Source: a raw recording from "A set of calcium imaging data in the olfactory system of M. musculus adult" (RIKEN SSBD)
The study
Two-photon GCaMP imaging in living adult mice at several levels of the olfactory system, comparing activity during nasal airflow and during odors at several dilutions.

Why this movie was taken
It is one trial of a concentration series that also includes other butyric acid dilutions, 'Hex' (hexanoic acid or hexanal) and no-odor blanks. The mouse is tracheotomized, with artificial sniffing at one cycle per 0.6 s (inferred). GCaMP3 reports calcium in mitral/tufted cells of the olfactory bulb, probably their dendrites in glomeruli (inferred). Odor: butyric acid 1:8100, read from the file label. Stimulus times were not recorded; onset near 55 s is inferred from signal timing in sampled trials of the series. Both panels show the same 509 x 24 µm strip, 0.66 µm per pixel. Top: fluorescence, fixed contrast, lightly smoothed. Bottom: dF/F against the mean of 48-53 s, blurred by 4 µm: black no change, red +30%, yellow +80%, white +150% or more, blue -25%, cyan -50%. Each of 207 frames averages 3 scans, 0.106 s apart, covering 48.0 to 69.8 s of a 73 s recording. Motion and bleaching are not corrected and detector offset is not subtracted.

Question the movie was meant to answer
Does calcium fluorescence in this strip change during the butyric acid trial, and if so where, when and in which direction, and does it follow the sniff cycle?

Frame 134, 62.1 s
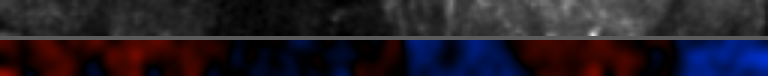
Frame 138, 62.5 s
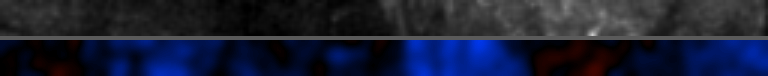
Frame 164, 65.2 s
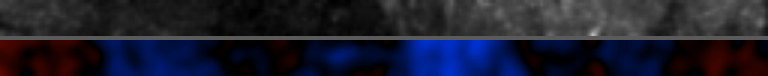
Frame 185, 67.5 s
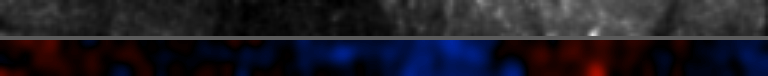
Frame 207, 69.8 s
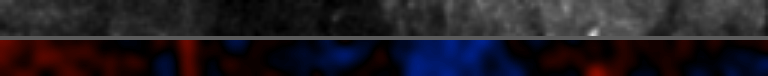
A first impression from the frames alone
A single narrow dendrite-like column lights up alone inside the quiet patch at the end of the movie. Seen: in the last frame a narrow stripe crosses the strip height at clearly raised dF/F while the rest of the patch stays near baseline, and a faint brighter line appears at the same place in raw fluorescence. The frame sampled at 69.2 s shows at most a trace there. About the same place is one of two foci that were strongest in the patch late in the odor response (about 58 to 61 s). Inference: one mitral/tufted apical dendrite or trunk may fire a burst that its glomerular partners do not share. That would break the territory-wide behaviour seen everywhere else and suggest a cell escaping the post-odor depression. It is in one displayed frame only, so a scan artefact or a passing focal change is a serious alternative.

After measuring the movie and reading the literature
One nerve-fibre-like streak brightens most as recording ends
In the last half second of this mouse smell-centre recording, one thin process brightens more than the tissue around it, possibly because a neuron became active, but it is not the only part that brightens, it was seen once, and the clip ends before the event can finish.

What cannot be shown comes first. The movie stops at 69.8 s, so whether this brightening rises and decays like a GCaMP3 signal is untested; there are no unaveraged scans, no axial reference and no label of single cells. The event is one occurrence in one of five movies.

What is seen: butyric acid drives the patch strongly; it then falls 20-30% below baseline and recovers by about 67-69 s. During frames 202-207 a stripe about 7 um wide brightens to 16-35%. Over the last five frames it averages 28.5% while tissue on either side averages 1.7%. The stripe bends, and its positions follow a ridge of the odor response within about 2 px over most rows. Registration finds no shift of frame or patch beyond 0.2 px. The first reader saw one frame; it is six.

What speaks against the reading. The process is not alone: other blocks of the patch step up by 21-24 points while the process steps 24-37, and a spot at x about 163 climbs from -25% to -8%. It was already 11% above flanks from 66.3 s. A scan of all columns finds 29 independent peaks of equal or greater z, the strongest a spot at x about 498 that came and went about two seconds earlier. The image match to the odor response, 0.52, is inside the null maximum of 0.61. A fit of small shift plus gain absorbs over half of the stripe's contrast, although the shift it needs is not measured.

At the same place in four other movies, no level above 0.12 occurs, against 0.27 here, though the largest step in Bua2700 (0.106) is near this one's 0.133, and falls on a patch-wide sniff peak.

Averaging, row projection and dF/F scaling could exaggerate or smear the event, but raw counts also rise, from about 20 to 26, over six frames.

The likeliest account, about even odds, is a calcium rise in one or a few M/T processes leading a smaller rise of their patch. Uneven sniff-timed recovery and a local focus change each remain plausible. Cell identity, burst firing and any effect of odor offset are inference.

The biology would be ordinary: adjacent rat mitral cells burst asynchronously (PMC4254087), and sister cells of a glomerulus differ (PMC5890244; PMC6597857). I could not open the source paper. What is left as new is small.

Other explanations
1. Uneven, sniff-timed recovery of the whole patch, with this process leading: about 20%. For: patch rises on sniff peaks at frames 201-202 and 205, other blocks step +21 to +24. Against: a gain of 1.16 cannot give 28% over 2%; the band does not fall much between sniffs.
2. Local focus or sub-pixel tissue change: about 20%. For: slow differential rise since 66.3 s, no axial correction, shift-plus-gain fit. Against: no shift measured in the patch, other regions unchanged. One plane cannot exclude it.
3. Photon noise or choice by eye: about 9%. For: base about 19 counts, 29 peaks at equal or higher z. Against: six consecutive frames and a level of 27% not reached in the other four movies there.
4. Scan artefact, splice or display processing: about 1%. The projection (summing rows), 3-scan averaging and smoothing can widen or smear a brief event and hide a single-scan glitch within a frame, but cannot make six consecutive raised frames from one scan. The dF/F division by a dim baseline enlarges noise; the rise is also seen in undivided counts, about 20 to 26. Excerpting at 69.8 s removes the decay.

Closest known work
Nearest: PMC4254087 (opened, passages read): rat mitral cells under urethane burst asynchronously even when adjacent (all 4 pairs on one electrode). Same: one output neuron active while its neighbour is not. Differs: somatic spikes, bursts over 100 s, no dendritic imaging, shared glomerulus unknown.
PMC5890244 (opened, passages): sister M/T cells of one glomerulus respond diversely to odors. Differs: evoked spikes.
PMC6597857 (opened, passages): two-photon imaging, distinct inhalation-linked dynamics among cells of one glomerulus. Differs: somata, evoked, averaged.
PMC3610170 (opened, passages): M/T dendrites imaged as whole glomeruli; no single-process event in those passages.
Left as new: at most the sight of one process leading its patch after an odor, once.

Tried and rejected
Single-frame artefact: rejected, six frames. Lateral motion: not measured by registration, though the shift-plus-gain fit leaves it open. Proportional gain: insufficient. 'Alone': rejected. 'Escaping post-odor depression': not supported, the patch is already at -6 to +14% in frames 191-207. 'Breaks territory-wide behaviour everywhere else': rejected; a self-limited spot at x about 498 rises near 66.5 s and fades by about 68.2 s without local shift and is the strongest step in this movie (z 7.1). The blank's column at x about 382 lies on a steep brightness edge (21 to 56 counts), so it is a weak parallel even with no measured shift. Sites x 104 in Hex300 and 495 in Hex100 showed broad brightening and are not used. Recurrence in Bua2700: not solitary. 69.8-73 s and raw scans were unavailable.

